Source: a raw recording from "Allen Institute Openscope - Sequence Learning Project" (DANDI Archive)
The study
Head-fixed mice on a running wheel passively watch three 2 s greyscale natural movie clips (A, B, C) while two-photon microscopy images four visual cortical areas at two depths each. Random-order sessions come before and after training on the fixed sequence A-B-C. The study asks whether neurons come to predict a learned sequence.

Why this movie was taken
One of many recordings, not chosen for what it shows; random-order session with no earlier training on record. Awake female mouse 677038, 92 days, Cux2-CreERT2;Camk2a-tTA;Ai93 (GCaMP6f in upper-layer excitatory neurons, brighter when a cell fires). Primary visual cortex, 175 µm deep, 69 min into the session. Left: fluorescence. Right: dF/F against each pixel's median in this clip, black 0%, white +42%. Flickering speckle is noise. 59.26 s, 142 frames, about 0.42 s apart, each averaging 4 raw frames, so brief events are blurred. Pixels 1.21 µm; motion-corrected, smoothed. Running speed 0 throughout. Onsets (s): A -1.2, 4.8, 6.8, 12.8, 40.8, 52.8, 54.8; B 14.8, 16.8, 18.8, 26.8, 44.8, 48.8, 50.8; C 0.8, 20.8, 22.8, 24.8, 28.8, 30.8, 32.8, 36.8, 42.8, 46.8, 58.8; grey 2.8, 8.8, 10.8, 34.8, 38.8, 56.8.

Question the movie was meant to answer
Which cells, if any, change in brightness, when, and does this relate to the clips or grey screen?

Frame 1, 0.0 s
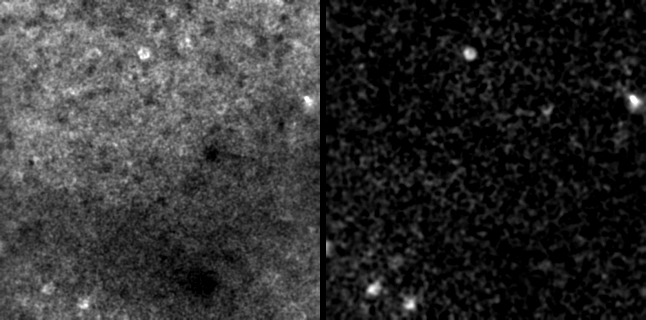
This is layer 2/3 of primary visual cortex in an awake, stationary mouse, where excitatory pyramidal cells receive visual drive from layer 4, local neighbours and feedback from higher areas. Spikes open voltage-gated calcium channels, and GCaMP6f binds the calcium that enters and brightens within tens to hundreds of milliseconds, then decays over several hundred, so each bright soma reports recent firing. The cell bodies sit in a haze of labelled dendrites and axons, the neuropil; the dark patches low and near the centre are probably blood vessels or their shadows. Firing in this layer is usually sparse, with each cell selective for particular image features. The random clip order lets us ask which cells follow A, B, C or grey before any sequence has been learned.

At 1.2 s into clip A, only a few cells are active. A cell at the right edge is strongest, a ring-shaped soma in the upper field (indicator kept out of the nucleus) is clearly raised, and two lie close together at the lower left. A faint crescent mid-field and a spot on the left edge are weaker candidates. Most of the population is near its baseline. These cells may be responding to A, but one moment cannot separate that from spontaneous firing; repeats of A can.

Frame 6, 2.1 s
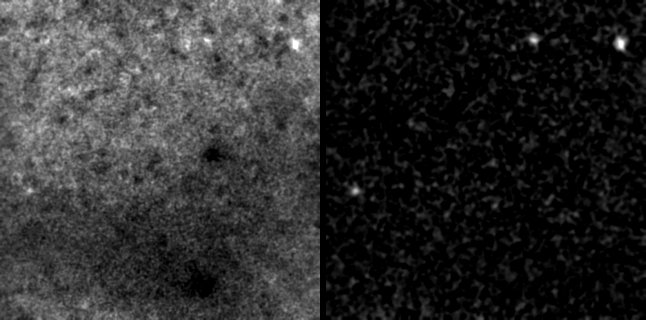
The active set turns over almost completely as A gives way to C at 0.8 s. The first cells fade while A is still playing: by 0.4 s the ring-shaped soma and the right-edge cell are faint, and one of the lower-left pair is gone while its neighbour lingers until then. Their spiking had probably stopped or slowed, letting pumps and exchangers clear calcium and GCaMP6f release it; the right-edge cell keeps a weak trace for about another second.

A cell in the left upper field brightens at 0.8 s only, too close to the switch to assign to A or C. The population is then nearly silent at 1.3 s. About 0.9 s into C, a cell near the upper right corner fires strongly and stays bright at 2.1 s, probably from a burst or continued spiking. Two weaker cells join it, one to its left and one near the left edge. These could be responding to a feature within C, but spontaneous firing remains possible until C repeats.

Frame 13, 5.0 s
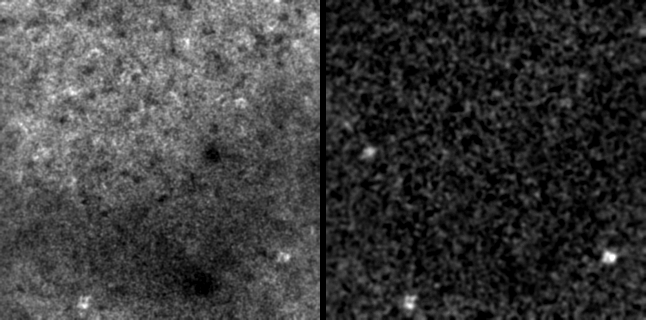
The network goes quiet under grey and then re-engages as A starts. Late in C, the bright upper-right cell and its left neighbour are already fading at 2.5 s and the left-edge cell is gone, so their spiking had probably stopped before the clip ended. A cell in the upper left corner begins to rise at 2.5 s, peaks at 2.9 s and is gone by 3.4 s. Because it started during C, it is not simply a response to grey. From 3.4 to 4.6 s no soma stands out, as expected when a uniform screen gives these feature-selective cells little contrast to drive them.

At 5.0 s, about 0.2 s into A, three cells light up together: one at the lower right, one at the bottom left and a weaker one at the left. The bottom-left cell is one of the lower-left pair that was active 1.2 s into the first A, so it is not tied to onset alone. The neuropil rises faintly across the field, probably because many axons and dendrites are driven by the onset, though stray screen light could contribute. This looks like an onset response; the next A, at 6.8 s, will test it.

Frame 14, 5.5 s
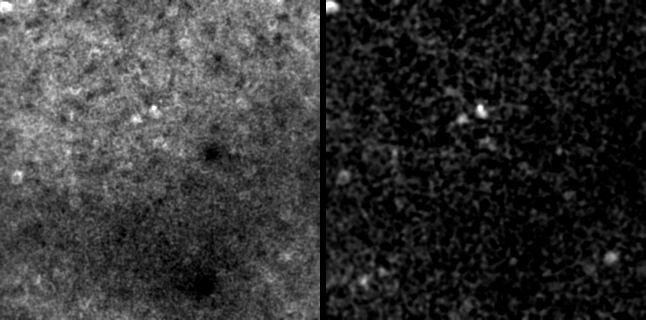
About 0.7 s into A, activity passes from the onset group to a different set of cells, as expected if each neuron responds to a particular moment in the clip. The bottom-left and left onset cells have dropped out and the lower-right one has dimmed, so their firing was probably brief and calcium is now being cleared. The faint neuropil rise has also partly subsided, which fits a short onset volley but does not exclude stray light.

The upper-left-corner cell fires strongly. It was last active across the C-to-grey switch, so it is not selective for one clip and may be partly spontaneous. Two neighbouring cells in the upper middle brighten together, with a weaker patch below them; shared input could explain this, but so could coincidence. A ring-shaped soma near the left edge and two weak spots at the lower left also rise. Neither spot coincides with a member of the pair seen 1.2 s into the first A: the nearer lies about 15 µm from the closer member, roughly a soma's width, so these are probably neighbouring cells and not a repeat.

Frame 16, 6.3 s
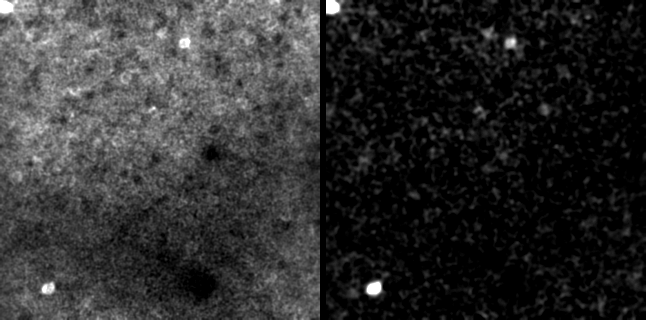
Within clip A the active set shifts again, and this time part of the shift may be a repeat. At 1.1 s into A, a lower-left cell, a cell right of the upper middle and a ring-shaped soma in the upper field are firing. The lower-left cell is far brighter at 1.5 s, probably because continued spiking adds calcium faster than it is cleared. The upper soma persists and the cell right of the upper middle is already fading.

The lower-left cell and the cell right of the upper middle are the same ones seen 1.2 s into the first A, the latter then only a faint crescent, so both may respond to the same moment of the clip. The upper soma lies about 53 µm from the one active in the first A, so it is a different cell. The right-edge cell, strongest then, stays silent, so not every earlier response recurs.

The upper-middle neighbours and the lower-right onset cell have largely dropped out by 5.9 s, consistent with brief firing. The upper-left-corner cell dips slightly and then surges, probably from continued or renewed spiking.

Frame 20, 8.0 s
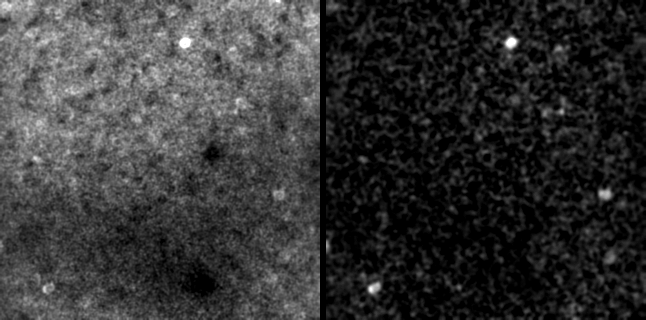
The second A in a row re-runs part of the first in the same order, the strongest evidence so far that some cells are locked to moments in the clip. First, the earlier late-A activity clears: the lower-left cell is almost at baseline by 6.7 s, while a cell at the upper right edge fires briefly just before the clip restarts.

At 0.3 s into the new A the lower-right cell fires, as at the last onset, although its earlier partners do not clearly join it. At 0.8 s two upper-middle neighbours brighten together. One of them also fired 0.7 s into the previous A, but its partner is a different cell, about 26 µm from the earlier one, so one cell repeats rather than a pair. At 1.2 s the lower-left cell returns for the third time at about this moment of A, the upper ring-shaped soma for the second, and the cell right of the upper middle weakly for the third.

Recurring visual features probably drive them; no learned prediction is needed. A right-side cell joins only this time, so responses still vary. The upper-left-corner cell lingers to 7.6 s, bridging the restart.

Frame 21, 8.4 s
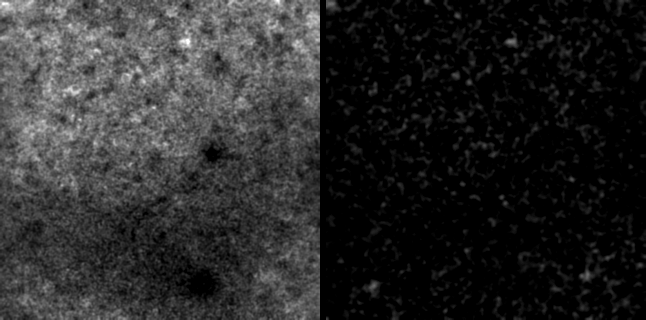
The late-A cells all fall toward baseline together about 1.6 s into the clip, before grey begins at 8.8 s, so the grey screen did not switch them off. The upper ring-shaped soma and the lower-left cell keep about half their signal or less, and the right-side cell is lost in the noise. If their spiking stopped soon after 8.0 s, calcium clearance and GCaMP6f's fast decay could account for this.

In the previous A, both repeat cells were still active 1.5 s in, with the lower-left one brighter than before. Response timing therefore recurs better than response duration, perhaps because of adaptation to the immediate repeat or a change in brain state.

The diffuse neuropil signal dims across the field at the same time. The tissue pattern stays unchanged, so this is probably a real drop in background activity rather than a shift in depth. No new cell clearly joins.

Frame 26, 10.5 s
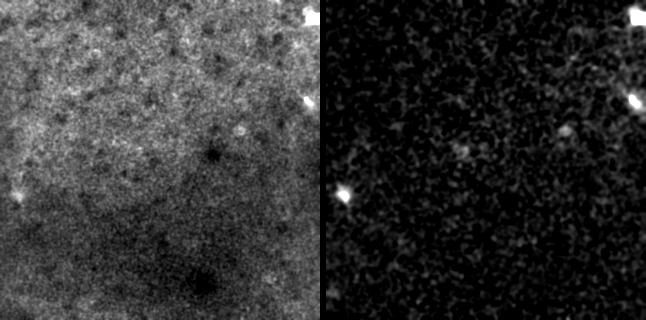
Grey does not silence this network: the uniform screen leaves only a few cells active, but those fire strongly. After near-quiet at the switch, the right-edge cell that led the first A fires about 0.4 s into grey and strengthens at 9.7 s, so it is not specific to A. Fine branches beside it brighten too, probably its dendrites, where back-propagating spikes would open calcium channels. They fade by 10.1 s while the soma stays bright, as expected if thin processes clear calcium faster.

A left-edge cell begins as an elongated streak at 9.7 s, then becomes a bright, compact soma. The upper-right-corner cell rises from weak to very strong between 10.1 and 10.5 s, with two weaker cells joining mid-field. Their staggered starts suggest spontaneous or internally driven firing, although responses to the removal of A remain possible; the next grey will help. The quiet first grey was therefore not typical.

The late-A cells stay silent, as expected without the clip that drove them.

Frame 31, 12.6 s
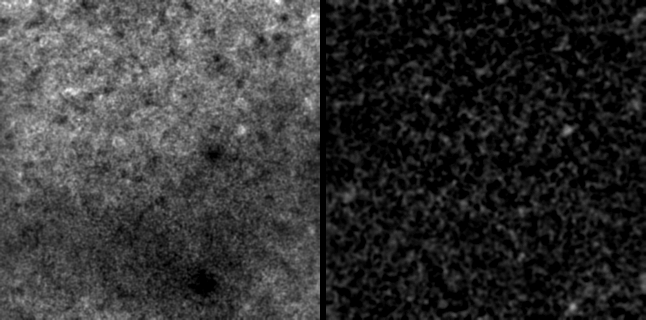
With the screen still grey, cells keep starting to fire, so this activity is probably generated inside the brain. The second grey period at 10.8 s follows the first with no change of image, yet a mid-right cell, only weakly active before, flashes strongly at 11.3 s. It dims by 11.8 s and is lost by 12.2 s, as expected from a brief burst followed by calcium clearance. This weakens the idea that grey activity is just a response to A's removal, though a delayed effect is not excluded.

The right-edge and left-edge cells decline over about 1.5 s, slower than the mid-right cell, so their spiking probably tapered off rather than stopping abruptly. The upper-right-corner cell weakens, then surges at 12.2 s and nearly vanishes 0.4 s later. A spot high on the left edge appears with it, as at 10.9 s. These may be paired bursts, but small movements at the image borders could contribute.

By 12.6 s the population is nearly quiet, giving a clean baseline for A at 12.8 s.

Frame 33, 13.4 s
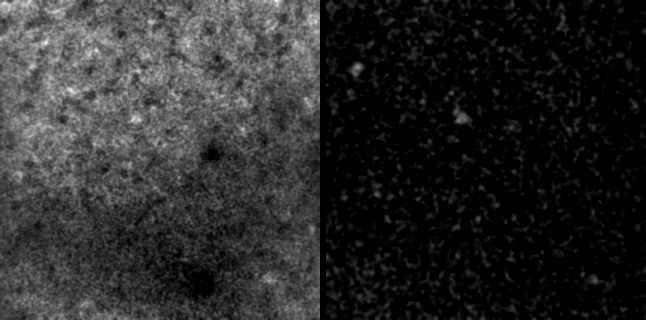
The third full showing of A recruits cells only weakly, and its onset only faintly matches the earlier ones. About 0.2 s in, a compact cell in the left upper field fires most strongly, then dims somewhat by 13.4 s, as expected if spiking has slowed and calcium is being cleared. It was not among the earlier A-onset cells, so spontaneous firing is as likely as a response to the clip. The lower-right onset cell shows only a faint rise in its usual place at this moment, its third at an A onset, and is gone by 13.4 s.

At 0.6 s, a two-lobed patch rises in the upper middle. It lies on the one cell that fired 0.7 to 0.8 s into both previous showings, so that cell's locking to this moment of A survives a 4 s grey gap. Its changing partners do not return.

The neuropil shows no clear onset rise over its level in the preceding grey and dims by 13.4 s. The same opening image was followed by a clear rise at 5.0 s, so that rise was probably neural activity and not just light from the screen.

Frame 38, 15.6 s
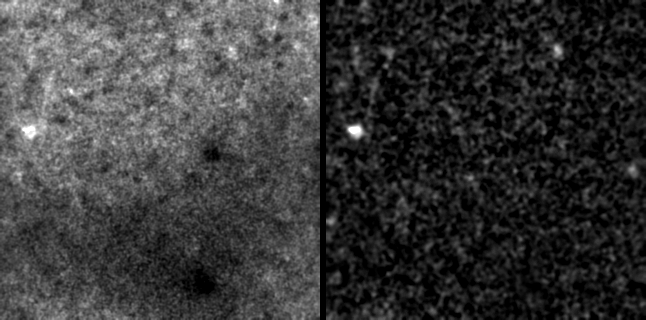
The late-A cells fire at their usual time, so their locking to this moment of the clip survives the grey gap. The upper ring-shaped soma brightens from 1.1 s into A, its third showing, and the lower-left cell joins faintly, then clearly by 1.5 s, its fourth. The cell right of the upper middle rises weakly with them, also its fourth. The upper-left-corner cell flares at 14.3 s, as it did late in the first full A, so A may drive it too. Two cells in the left upper field are also raised, one of them since A began. Most have faded by 14.7 s, again before the clip ends.

A ring-shaped soma at the left edge is already firing at 14.7 s, so it is probably not answering B, although frame averaging could straddle the switch. By 0.3 s into B it is stronger, joined by a neighbour to its upper right and an upper-middle cell that matches the one seen 0.6 s into A, so that cell is probably not selective for A.

At 0.8 s a different left-side cell fires strongly, with a thin process above it, probably a dendrite. The left-edge ring vanishes within one frame, as other cells did at 0.4 and 5.5 s, so a short burst and fast clearance suffice. The diffuse background rise could be neuropil drive or stray light. B's repeat at 16.8 s will test these candidates.

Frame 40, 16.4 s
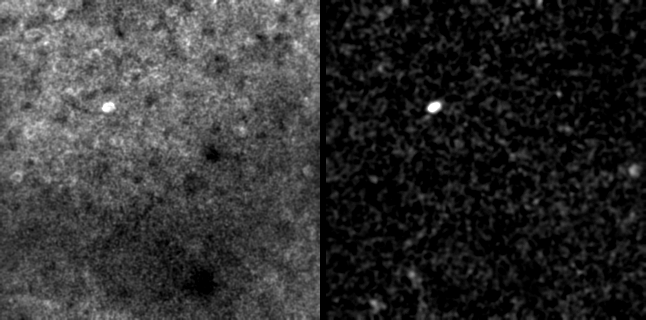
Activity in B passes from one cell to another, as it did within A, but with only one showing of B this order could still be chance. The left-side cell that fired at 0.8 s into B is weaker at 1.2 s and is then nearly lost, as expected if its burst ended and calcium was cleared. The process above it fades too. A cell in the left upper field rises at 1.2 s, and a soma cut by the top border flashes in the same frame.

At 1.6 s into B, a compact soma in the left upper field goes from little or no signal to the strongest in the field within one frame, probably through a burst of spikes. A right-edge cell, weak since 15.6 s, holds a steady signal, so it probably keeps firing at a low rate. It lies about 84 µm from the right-edge cell that fired in grey, so it is a different neuron. Two faint patches appear at the lower left.

The next B reaches this moment at 18.4 s.

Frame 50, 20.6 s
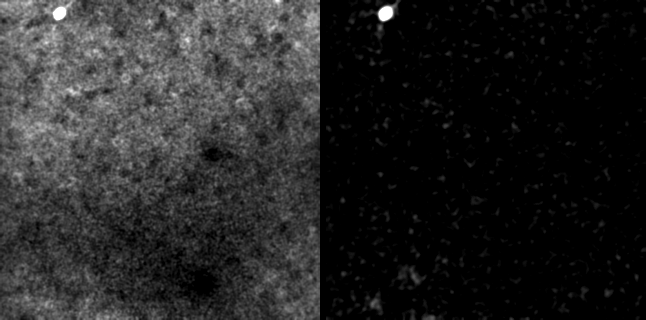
Several cells keep time with B, as others kept time with A. The compact soma that fired so strongly 1.6 s into B has cleared its calcium by 16.8 s. It fires again 1.3 s into the next B, is fading by 1.7 s, and returns weakly 1.4 s into the third. Adaptation to the repeated clip could explain this decline in strength, as could variable excitability.

The right-edge cell seen in the first B rises again in the second, strongest at 1.3 s, and in the third, from 0.5 s. It was silent in A and grey, so B probably drives it. The lower-left patches appear between about 1.3 and 1.8 s in all three showings, one or two at a time, so a late-B feature may drive them too. The left-side cell's strong response at 0.8 s returns only faintly in the second B and not in the third.

At 20.6 s, just before C, a cell about 68 µm in from the upper-left-corner cell bursts strongly, lighting thin processes that are probably its dendrites; the corner cell itself stays silent. The neuropil rises modestly around the middle of each B and is dim by 20.6 s.

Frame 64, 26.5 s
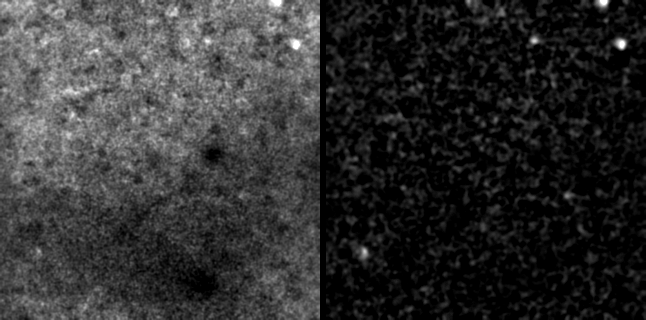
Three showings of C in a row bring back several of the same cells at matching moments, making C-driven firing likely. The border cell near the upper right, which also fired from 0.9 s into the first C of the movie, fires in all three: very strongly 1.1 s into the first, moderately at 1.2 s in the second, and very strongly from 0.8 to 1.7 s in the third. Its top-edge neighbour joins clearly only in the third.

A cell to their left fires at 1.6 s into the second C and, more weakly, at 1.7 s into the third, as it did late in the movie's first C, making it a late-C candidate. A left upper-field cell fires 0.3 to 0.7 s into the second and 0.4 s into the third, but not in the first. A weak lower-left cell rises at 1.1 to 1.3 s in all three. So C, too, is passed from cell to cell.

The cell that burst just before C falls to a weak ring by 21.4 s as calcium clears. It was already firing before the clip began, so C did not start it. Another lower-left cell joins at 26.5 s, with no C repeat yet.

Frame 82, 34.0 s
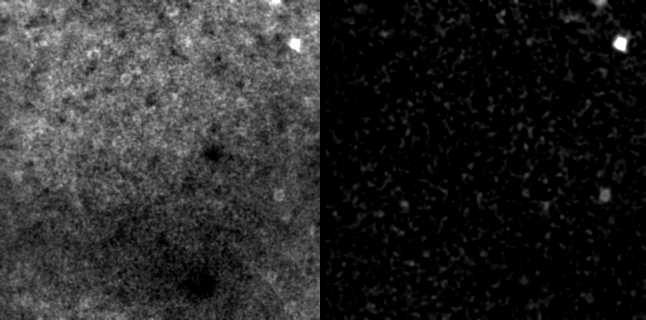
C keeps calling back its own cells after an intervening B. The border cell fires weakly 1.0 s into the first new C, fading by 1.5 s, then very strongly at 1.1 s into the second and 0.8 to 1.2 s into the third. Its timing is therefore steady while its strength varies, perhaps with excitability or brain state. The late-C cell to its left fires strongly 1.5 s into the first and 1.6 s into the second, so a late-C feature probably drives it. A ring-shaped soma near the top fires alongside it in the first.

In B, the border cell's signal is almost gone by 0.5 s while its top-edge neighbour stays bright, so the two can fire separately. B's right-edge cell returns from 1.4 s and the cell that burst before the last C fires again at 1.8 s, but the compact late-B soma misses this showing.

A weak left upper-field cell 0.3 to 0.7 s into the second C is the one seen early in C before. A right-side ring-shaped soma, last seen in A, is active in the second C and again 1.2 s into the third. Otherwise firing is sparse.

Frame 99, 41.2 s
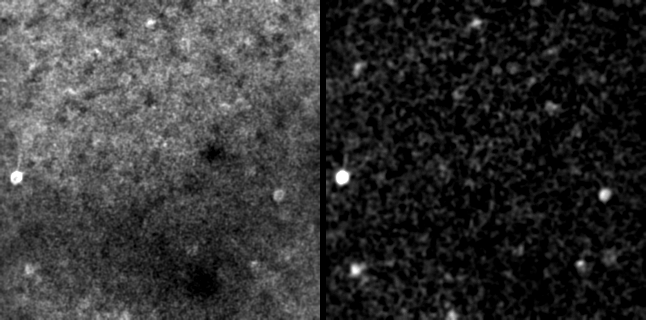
The network alternates between silence and strong bursts, then re-engages broadly when A returns. The border and late-C cells fire at their usual times as the last C ends; from 0.5 s into grey the field is silent. In the next C the border cell returns moderately at 1.0 s, while the late-C cell stays silent. Just before C ends, a left upper-field soma fires strongly.

The second grey is not quiet. The right-side ring-shaped soma fires at 0.3 s, then at 0.7 s a cluster in the upper field bursts together, including the cell that fired before the switch, now bright again, and one near the top. By 1.1 s the former has dimmed to a weak ring while the latter still fires, and a thin left-side process brightens, probably a dendrite. The top cell outlasts grey. With no image on screen, this looks internally generated.

About 0.4 s into A, several cells are active over a faint diffuse rise. The lower-right onset cell is weakly raised in its usual place, but the brighter lower-right and lower-left cells are others. The brightest, at the left edge with a process above it, is the ring that fired across the A-to-B switch and late in this C. The right-side ring has also fired in C and grey. Neither looks A-selective.

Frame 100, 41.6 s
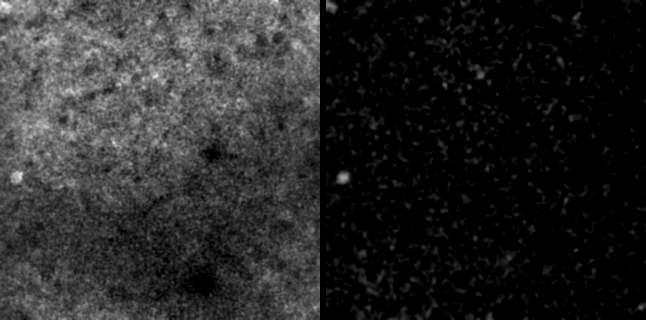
The volley that opened A collapses within one frame, leaving only the strongest cell with a clear signal 0.8 s into the clip. The left-edge soma falls from saturation to a moderate glow and the process above it is lost, as expected if its burst has ended and a thin dendrite clears calcium faster than the soma. The lower-left cell, the right-side ring and the lower-right cells drop into the noise. A short onset response fits the A-onset at 5.0 s, where the partners also faded within half a second.

The neuropil dims across the whole field with them, while the tissue pattern stays the same, so network activity probably fell as a whole. The upper-left-corner cell, often active late in A, shows a weak signal.

A faint spot in the upper middle lies about 42 µm from the nearest cell that fired 0.7 to 0.8 s into earlier showings of A, so it is not a repeat; the upper-middle cell that recurred in three showings is silent this time. The late-A cells, due from about 1.1 s, are the better test.

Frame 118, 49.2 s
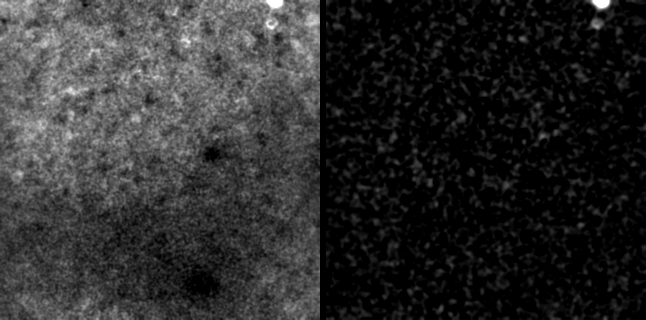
The late-A cells pass their test. At 1.2 s into A the lower-left cell and the cell right of the upper middle fire together, brighter than in most earlier showings, and at 1.6 s the lower-left one is still very bright and the upper-left-corner cell joins. The upper ring-shaped soma is only faintly raised. Their locking to A has survived 26 s of other clips and grey.

The left-edge cell rebrightens as A gives way to C and is gone by 43.7 s. In that C the left upper-field early-C cell fires at 0.5 s, but the border and late-C cells miss their turn, their only joint absence here. In the next C the border cell and its top-edge neighbour are very bright at 1.1 s, and the late-C cell fires at 1.5 s. Timing recurs while excitability or brain state may decide whether cells fire. A right-of-centre cell lights as both of these C clips end, as it did at the end of earlier ones.

In the B between them, the population is nearly silent at 0.6 s, then the compact late-B soma fires at 1.4 s and the lower-left patches follow.

In the last B, by 0.4 s the border cell has cleared its calcium, but the top-edge cell remains saturated, with a weak ring-shaped soma below it. The top-edge cell probably keeps spiking beyond C.

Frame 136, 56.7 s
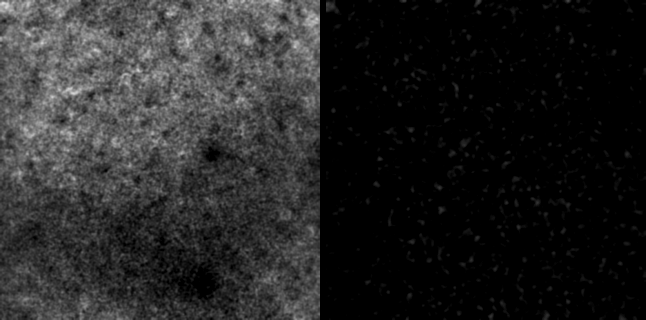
Both B and A re-engage their own cells. In the first B, the right-edge B cell is raised from 0.8 to 1.6 s and the compact late-B soma fires at 1.2 and 1.6 s. In the next B the compact soma fires at 1.3 s and the lower-left patches at 1.3 to 1.7 s, while the right-edge cell is silent. B therefore drives several cells, though not all of them each time. The top-edge cell is down to a trace at the end of one B but bright again 0.5 s into the next, so its activity in B is not simply a carry-over from C.

A returns about 10 s after its last showing ended. The lower-right onset cell fires moderately at 0.2 s. At 1.4 s the lower-left late-A cell is very bright, probably from a burst, while the upper ring-shaped soma shows only a faint trace, so the two are driven at the same moment but vary independently. In the immediate repeat the onset cell fires again at 0.3 s, and a two-lobed patch near mid-field at 0.7 s lies over 40 µm from the upper-middle cells seen before. The lower-left cell and the one right of the upper middle then return weakly at 1.5 s, beside a strong upper-left-corner cell.

Just before grey nearly all cells are silent and the neuropil is dim.

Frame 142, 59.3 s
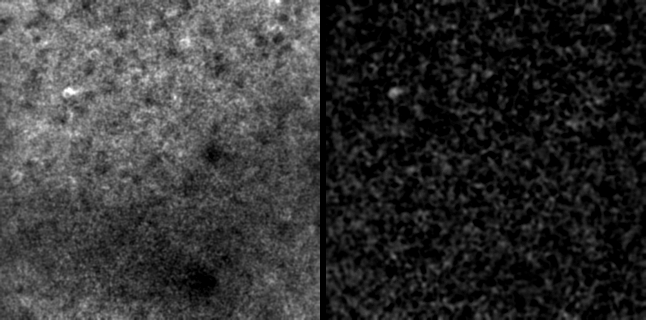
The network stays silent through this 2 s grey period and stirs only once C begins, so grey permits internally generated firing but does not reliably evoke it. No soma stands out from 57.2 to 58.8 s. About 0.4 s into C, one compact cell in the left upper field brightens moderately within a single frame, probably from a few spikes. It is the same cell that fired 0.3 to 0.7 s into four earlier showings of C, including 0.5 s into one at 43.3 s, so C's opening probably drives it, though not every time.

A diffuse rise spreads across the field at the same time. C's onset may be driving the neuropil; stray screen light could add to it, but the same moment of earlier C showings often brought no such rise, so light alone is unlikely.

The recording stops before C's border cell is due. Overall, sparse firing recurs at set moments in all three clips, most reliably in late A and mid C and somewhat less so in B, consistent with feature-driven responses of varying strength; nothing here requires prediction.

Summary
Layer 2/3 pyramidal cells fire sparsely: visual input and local activity drive spikes, calcium enters, and GCaMP6f brightens until calcium is cleared. Over 59 s, usually only a handful of cells were active at once, and many fired at set moments of a clip.

In A, a lower-left cell fired about 1.1–1.6 s after onset in all seven showings (0.0, 6.3, 8.0, 14.3, 42.0, 54.2, 56.3 s). A cell right of the upper middle joined it in six. An upper soma joined clearly in three (5.9–6.3, 8.0, 14.3 s) and then only faintly. A lower-right cell rose at all six recorded A onsets, weakly in some, and occasionally elsewhere.

In B, a compact left upper-field soma fired at about 1.2–1.7 s in six of seven showings (16.4, 18.1, 20.2, 46.2, 50.0, 52.1 s), missing the one at 26.8 s. A right-edge cell fired in five of seven.

In C, the border cell near the upper right fired at about 0.8–1.3 s in nine of ten full showings, failing only in the one at 42.8 s. A late-C cell fired in seven of ten.

Grey contained bursts from 9.2 to 12.2 s and at 39.5 s, yet near silence from 57.2 to 58.8 s.

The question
Largely answered. Individual cells clearly change brightness, and some are convincingly tied to late A, late B, or mid and late C, with strengths that vary or sometimes fail. No place in the field fired at matching times across the six grey periods. Some activity crosses clip boundaries or occurs without changing images, so it is probably spontaneous. Other work likewise finds that few V1 cells respond to any one natural image and that responses vary between trials [PMC7018721]. The diffuse neuropil signal rose and fell, but the tissue pattern stayed stable, so depth shifts are unlikely to explain these results. Few repeats and 0.42 s frames limit certainty. Nothing here requires prediction, and one untrained, random-order session cannot test learning.

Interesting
1. *Bursts under grey (9.2–12.2 and 39.5 s).* Cells started at different times without image changes, or burst together 0.7 s into grey, suggesting internally generated activity. Moderately sure; delayed responses to the removed clip remain possible. Test with many long grey periods and darkness, tracking pupil size as a measure of arousal.

2. *One cell shared by two clips.* An upper-middle cell fired 0.6–0.8 s into the first three full showings of A, then not in the last three, and 0.1–0.5 s into most showings of B, usually weakly. The clips may share a feature it prefers, and its A response may adapt. Moderate confidence. Test with more repeats, receptive-field mapping and shifted clip start times. A right-side soma active in A and C (8.0, 34.0 s) also fired in grey at 39.1 s, so clip drive is doubtful there.

3. *Thin processes brightening with somata (9.7, 15.6, 41.2 s).* These are probably dendrites invaded by back-propagating spikes. Moderately sure they are dendrites, less sure they belong to those somata. Test by tracing them in a volume stack and imaging faster in sparsely labelled cells.

